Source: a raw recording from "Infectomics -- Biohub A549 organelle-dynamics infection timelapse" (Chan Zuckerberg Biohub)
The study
Live human A549 lung adenocarcinoma cells carrying fluorescent reporters are filmed on Mantis, a combined label-free and light-sheet microscope, under three conditions: uninfected, dengue virus (MOI 5) and Zika virus (MOI 5). Each condition has 81 fields in one well.

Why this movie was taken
It is one field of the Zika well (B4) in this systematic collection; nobody chose it for what it shows, and it may be uneventful. Left panel: fluorescence, green = CAAX-mScarlet (plasma membrane), magenta = H2B-IFP (nucleus). Right panel: label-free phase of the same field, one plane. No channel reports which cells are infected. There are 11 frames, 120 min apart, from 5 h to 25 h after infection (taking the archive's 'hours post perturbation' as the first frame); virus addition is not filmed. Scale 0.260 µm per pixel. Fluorescence is a projection that may not span the cells' whole depth, shown with gamma 0.7 and fixed contrast; the brightest parts can saturate. Bleaching, drift and focus are not corrected. Fields of one well can overlap, so they are not independent replicates.

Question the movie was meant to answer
Do the shape, membrane, nuclei, number or label-free texture of the cells change between 5 and 25 h after Zika virus infection, and if so, how and when?

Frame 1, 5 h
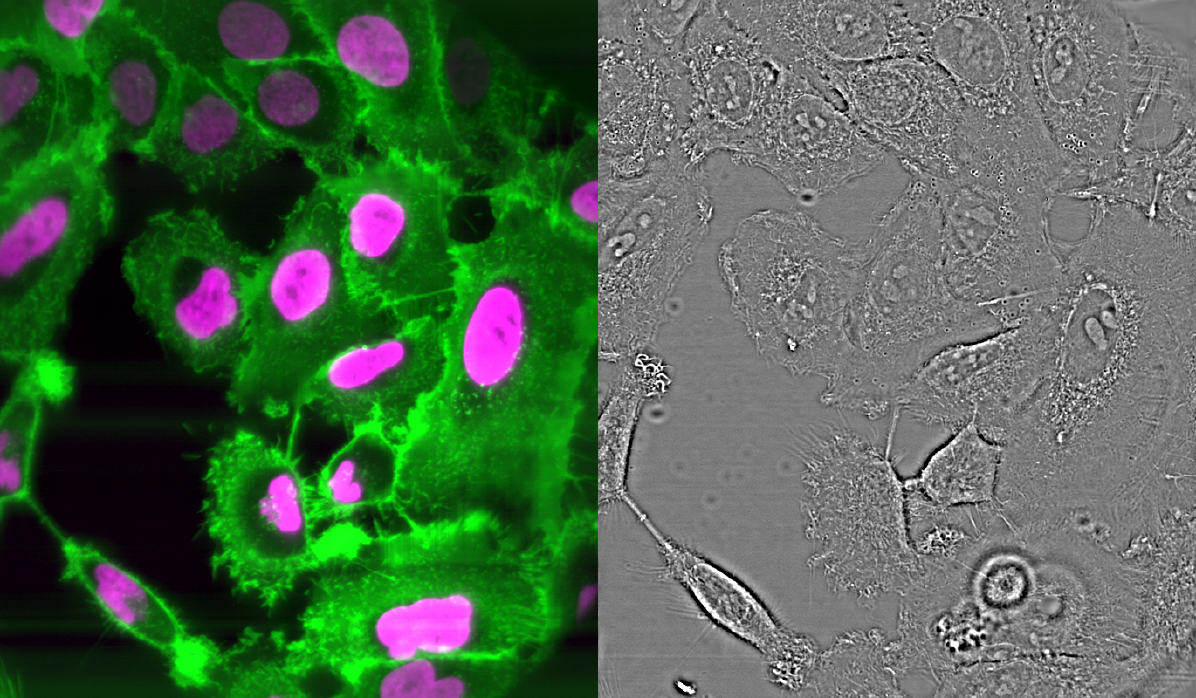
A549 cells are lung epithelial carcinoma cells that spread flat, adhere to their neighbours and crawl into open space. Here they form a patchy, subconfluent sheet bordering bare substrate. CAAX-mScarlet, anchored by a lipid tail, outlines the plasma membrane with its short protrusions and thin intercellular strands. H2B-IFP marks chromatin, and its uneven brightness between nuclei probably reflects expression level or depth more than infection.

In other work, Zika enters by endocytosis, and its RNA is translated and copied on remodelled ER beside the nucleus. Progeny typically appear later in the first day, and overt damage often later still. The experiment asks when that hidden program alters cell form; at MOI 5 most cells should meet virus, but nothing here identifies which are infected.

At 5 h most cells look viable, being well spread with smooth interphase nuclei, clear nucleoli and granular perinuclear organelles in phase. Some already differ: two neighbours near the gap have small, lobed nuclei beside CAAX-poor cytoplasm, another nucleus is indented, and a spindle-shaped cell has retracted to a narrow body with membrane-rich clumps at its ends. With no earlier frame, these could be pre-existing variation, recent division, stress or early infection. The rounded body and granular clump over a lower cell are probably dying-cell remnants.

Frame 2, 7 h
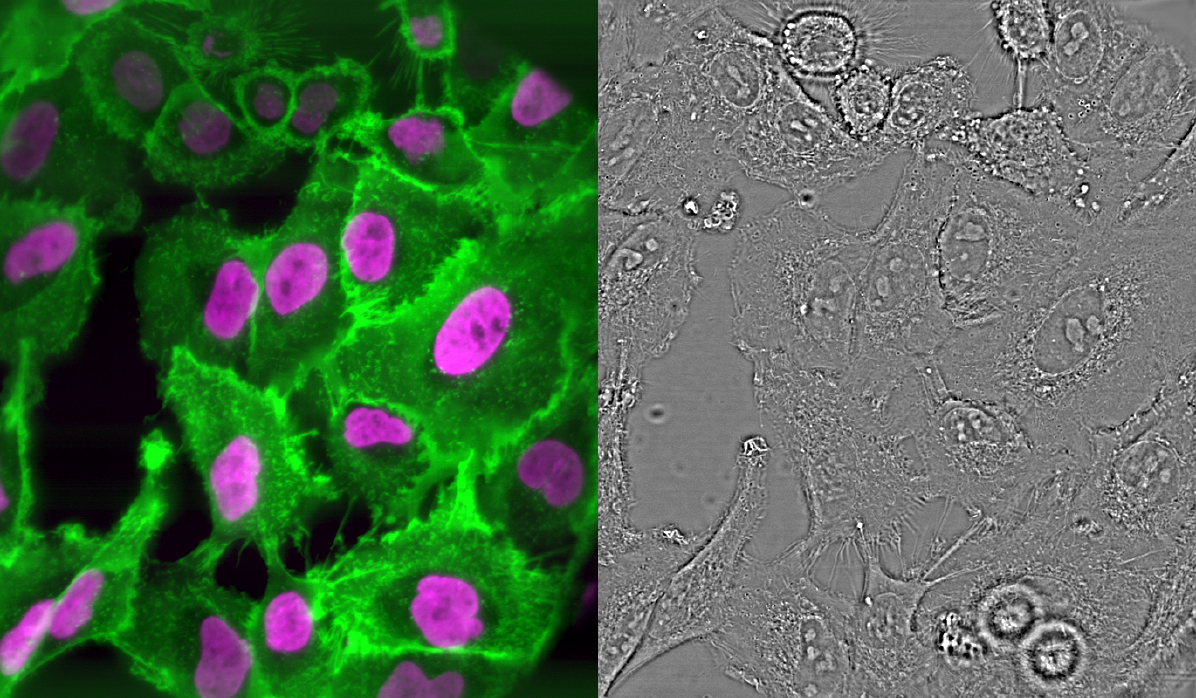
Between 5 and 7 h the sheet crawls into its open space, roughly halving the largest bare gap from about 2,900 to 1,500 µm², and it probably keeps dividing, with no general injury. The cells beside the gap reorganise. A broad cell with a smooth oval nucleus now occupies the site of the small, lobed-nucleus pair, trailing membrane strands to the cells below, which suggests crawling while still attached. The indented nucleus above has also become oval, so these early irregularities look reversible or positional rather than progressive damage, although two-hour gaps leave some identities uncertain. The retracted spindle cell may have respread into the tapered cell with a membrane-rich tip.

In the upper sheet, where cells were flat, one is now round with fine radial retraction fibres and faint, compact H2B. Next to it, two small rounded cells probably are new daughters. Rounding of this kind fits mitosis, but stress or early death can resemble it; the next frame should help distinguish them. Two round bodies now sit on the lower cell, yet its nucleus and spread membrane persist. Any viral replication remains morphologically silent here.

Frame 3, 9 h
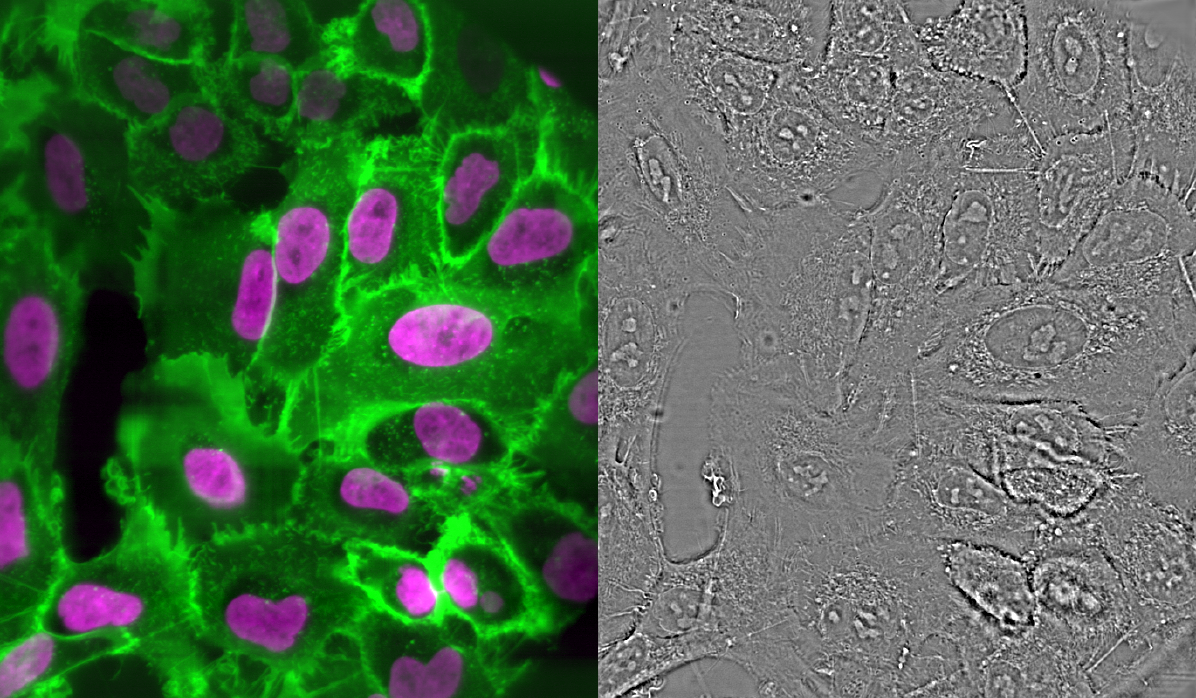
Between 7 and 9 h the sheet closes much of its open space. The gap-edge cell flattens into a broad, smooth lamella, typical of actin-driven protrusion, and fills the holes its trailing strands had bridged, while cells across the gap also advance. The tapered cell has probably pulled back and spread, leaving a blebby, membrane-rich remnant at the edge.

The upper small pair has flattened into neighbours with similar nuclei, which supports their being daughters. No round cell or corpse remains where the fibre-anchored one stood, and two small, similarly dim interphase nuclei now flank its position. These are probably its daughters, which favours mitosis over death. Lower down, two compact nuclei meet at a CAAX-rich contact where the lobed-nucleus cell lay, suggesting another recent division. A small H2B body beside one nucleus could be a micronucleus. Just above, H2B fragments lie in a distinct, dark-rimmed cell, so missegregation or death is possible there.

These isolated irregularities do not establish a Zika effect, as the sheet still spreads and apparently divides.

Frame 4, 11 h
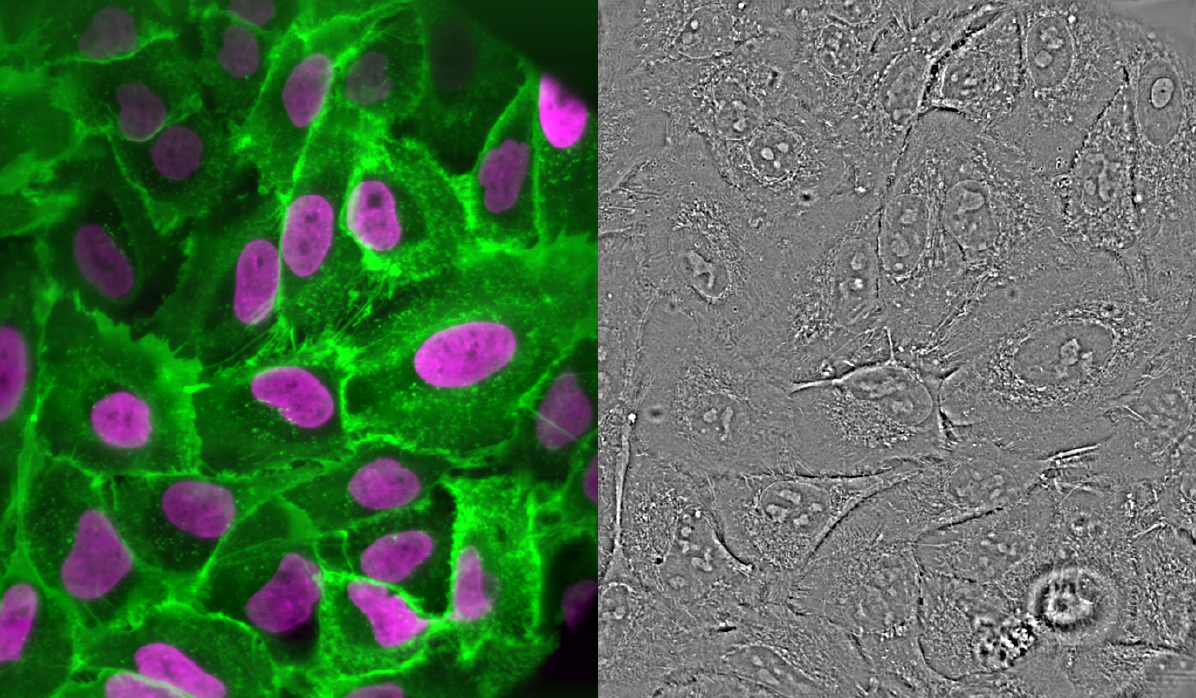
The epithelial sheet finishes closing the elongated gap: the gap-edge cell has moved about 28 µm into it, and its lamella now meets the cells opposite along a narrow CAAX-mScarlet-rich seam where substrate was bare at 9 h. Contact probably slows further protrusion there. Other cells follow, with kidney-shaped and oval nuclei now occupying the area behind it. Migration seems enough to account for these arrivals, though two-hour steps make some identities uncertain. Fine strands linking the kidney-nucleus cell to neighbours suggest adhesions being pulled as it moves.

The compact pair in the lower sheet has separated into two cells with larger, angular nuclei, consistent with daughters respreading, but the division is incomplete. One nucleus tapers toward the other along a thread carrying H2B as well as CAAX, probably a chromatin bridge, and the small H2B body persists beside its sister as a likely micronucleus. Both fit missegregated or fused chromosomes. The separate H2B fragments are no longer evident. A round body and granular clump now lie there in phase; because an elongated nucleus and spread membrane persist beneath the round body, it is probably a detached dying cell or debris.

Nuclei elsewhere remain intact, so no general Zika-associated injury is apparent at 11 h.

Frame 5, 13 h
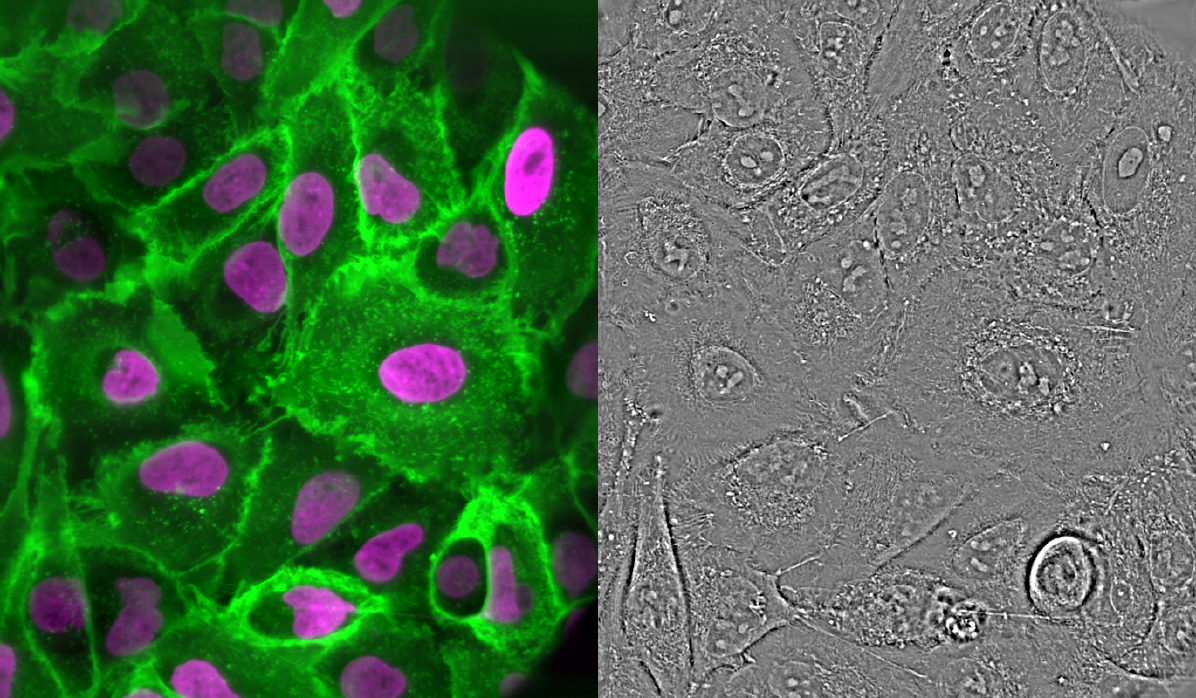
The sheet keeps rearranging after closing its gap, but the gap-edge cell has slowed, moving about 11 µm after 28 µm in the previous interval, as expected once contact restrains protrusion. A different cell, with a large oval nucleus and lying well behind the former gap, now spreads widest with a ruffled, CAAX-rich margin, and strands join it to the cells above. The kidney-nucleus cell has probably crawled away from it toward the lower sheet, although identities there are uncertain.

In the lower sheet, the round body I took for a detached dying cell or debris now coincides with a round H2B nucleus in CAAX-poor cytoplasm. A neighbour's CAAX-rich membrane nearly encircles it, beside that neighbour's elongated nucleus. This looks like a cell-in-cell arrangement, probably entosis or engulfment; a rounded cell wedged among or above its neighbours could look the same in projection. That neighbour and the cell carrying the granular clump are the recent sisters, and the H2B thread between them has lengthened. The clump-bearing cell's nucleus is deeply notched and tapers into the thread, so bridge tension may contribute. A lower-edge cell has narrowed into a spindle.

These changes remain local and cannot be assigned to Zika; most other nuclei look intact.

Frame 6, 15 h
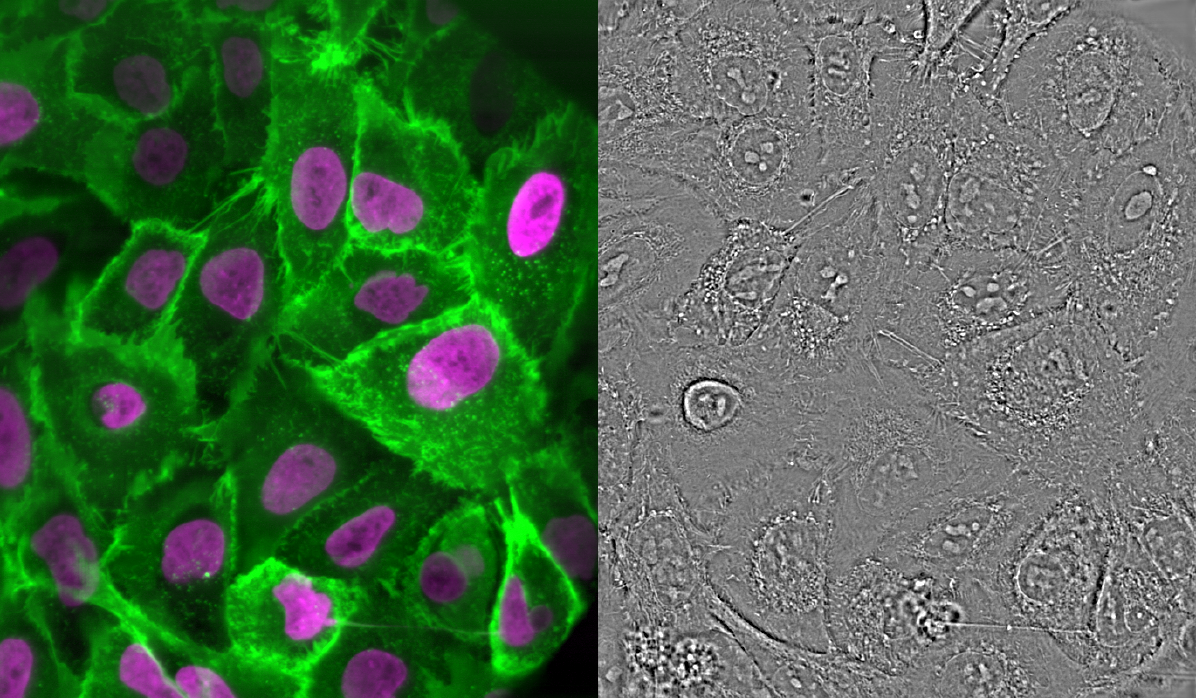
The sheet is trading space between neighbours: the large-nucleus cell retracts its far margin and becomes triangular, so its membrane is less spread and CAAX-rich along its upper edge. The lobed-nucleus cell beside it probably crawls into the vacated space and flattens a lamella there. Its nucleus stays wrinkled, perhaps from slack lamina or crowding. Strands stretching between cells above suggest pulled adhesions.

Below, the enclosed round cell is no longer refractile. Its round H2B nucleus appears to lie in a spread cell, and the enclosing neighbour has separated into a narrow triangle, still tied to its sister by the H2B thread and still carrying its small H2B body. This weakens my entosis reading: a cell wedged among or above neighbours has probably respread.

A smaller dark-rimmed body now coincides with the gap-edge cell's nucleus, which is indented and has shrunk from about 250 to 190 µm² without becoming brighter in H2B. The cell's membrane remains spread, so a perched cell pressing on it is at least as plausible as early death. A coarse, refractile granular mass at the lower edge shows little reporter signal, fitting dying-cell debris.

These disturbances remain scattered, without a shared change attributable to Zika.

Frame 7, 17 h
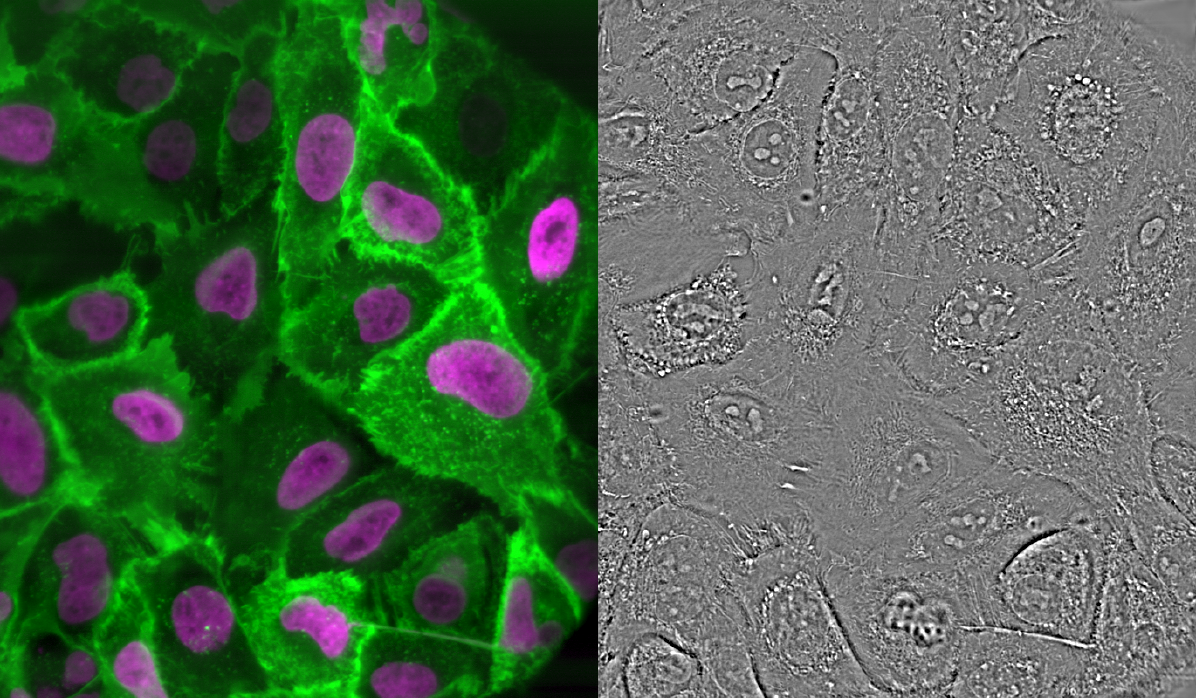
The sheet keeps trading neighbours, and one possible death now looks unlikely. The gap-edge cell, where the dark-rimmed body lay over a shrunken nucleus, has moved little and now holds an elongated nucleus of about 280 µm² with clear nucleoli in spread cytoplasm. Its nucleus has probably recovered from compression as a perched cell or body left.

The compact granular cell has slid away, and its strands to the upper cells are gone, fitting released adhesions. The triangular cell stays spread while its nucleus becomes kidney-shaped. Its wrinkled-nucleus neighbour becomes rounder but keeps a scalloped edge, so this deformation persists. In the lower sheet, the H2B thread still joins the two sisters across about 40 µm.

A cell with a multilobed or fragmented nucleus now lies at the upper border, suggesting missegregation or stress. Refractile granules gather more sharply around two nuclei, perhaps lipid droplets or endolysosomes. Zika gathers ER into perinuclear compartments in other cells from about 16 h (PMC10754076), but organelle movement or focus could explain these few cells, and no sheet-wide injury is apparent.

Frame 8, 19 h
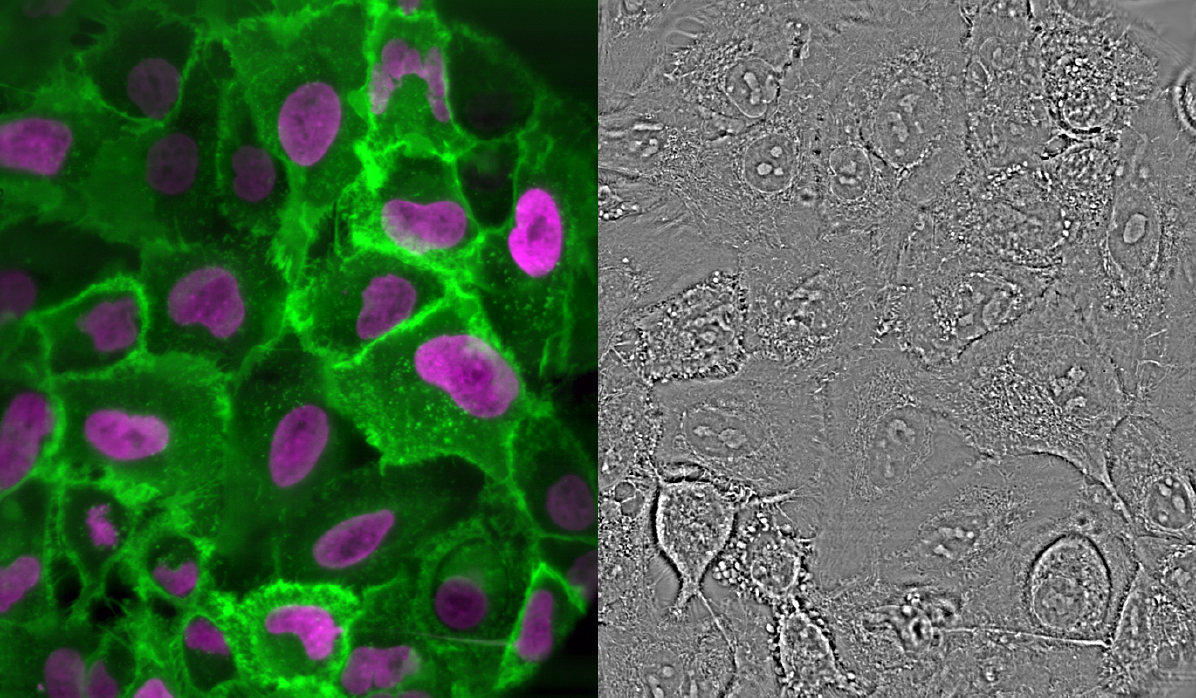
The sheet keeps dividing late into the first day. In the lower sheet, the cell with the lobed nucleus has probably contracted into a smooth, dark-rimmed teardrop with a trailing tail, and its H2B is condensed into a small irregular bar, as in prometaphase or metaphase. Beside it, two small, granular cells with compact nuclei of about 105 µm² have replaced the cell with a 250 µm² nucleus, fitting new daughters; stress or early death remains possible until they respread.

The triangular cell and its wrinkled-nucleus neighbour straighten their serrated border into a CAAX-rich seam, probably under contractile tension. The neighbour's nucleus turns angular against it, while the triangular cell's free margin becomes concave. The round-nucleus cell farther across has an oval dark rim and surrounding CAAX ring, reviving cell-in-cell as an alternative to wedging.

Near the upper border, the multilobed nucleus persists as a horseshoe. The granule-ringed cell has probably divided: its single, very dim nucleus of about 175 µm² has given way to two equally dim ones of about 105 and 100 µm² in two small, granular cells. Division therefore continues in granule-rich cells, and none of this establishes a Zika effect, since neighbours remain spread.

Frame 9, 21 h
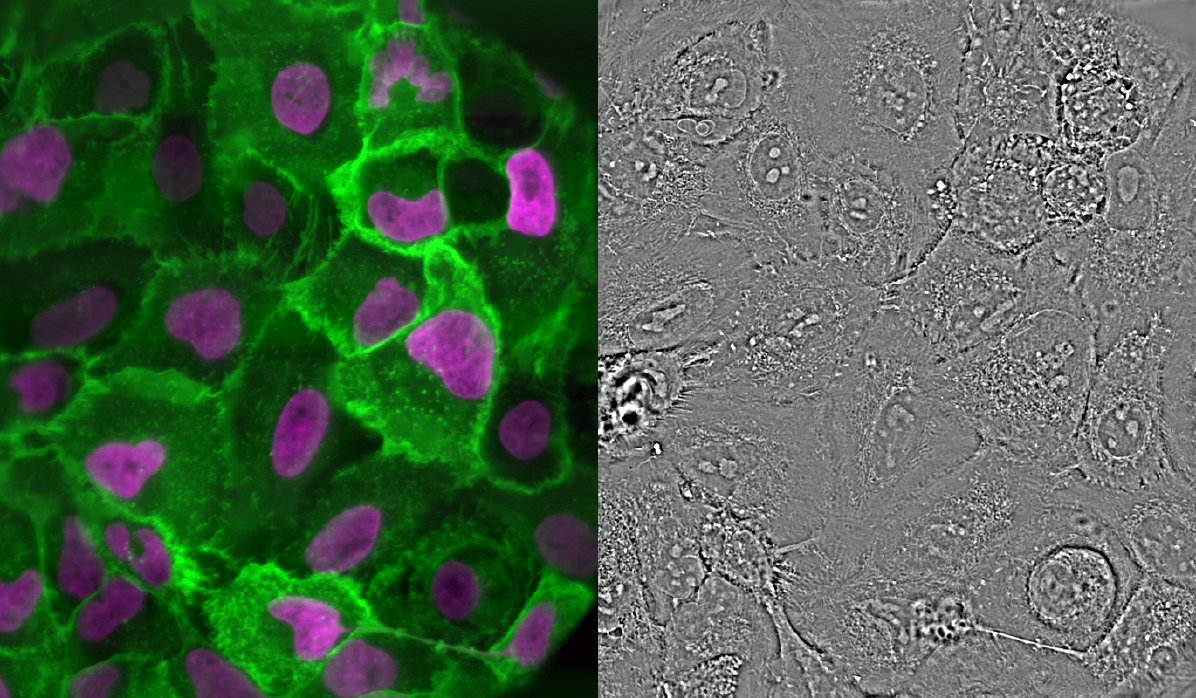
The sheet probably completes a division while some cells contract. In the lower sheet, the teardrop cell and its condensed H2B bar have given way to spread cytoplasm with two compact, similarly dim interphase nuclei, probably its daughters, favouring mitosis at 19 h over death. The brighter nucleus beside them is notched or paired around a small hole and probably belongs to one of the granular daughters seen at 19 h, which stays contracted and granular instead of respreading.

Near the upper border, one of the two small, reporter-poor cells has rounded up between the kidney-nucleus cell and its bright-H2B neighbour, whose nucleus is now concave towards it, so pressure is likely. The kidney nucleus bends farther into a crescent around CAAX-poor cytoplasm. Zika gathers ER into perinuclear replication compartments in other cells (PMC10754076); whether such a mass would dent the nucleus is a guess, crowding or organelle clustering could do so too, and indented nuclei were present at 5 h.

Across the sheet, the compact granular cell has probably contracted into a refractile mass with a small nucleus, suggesting stress or early death. The dark-rimmed round-nucleus cell persists, so wedging or cell-in-cell remains unresolved. Most neighbours stay spread.

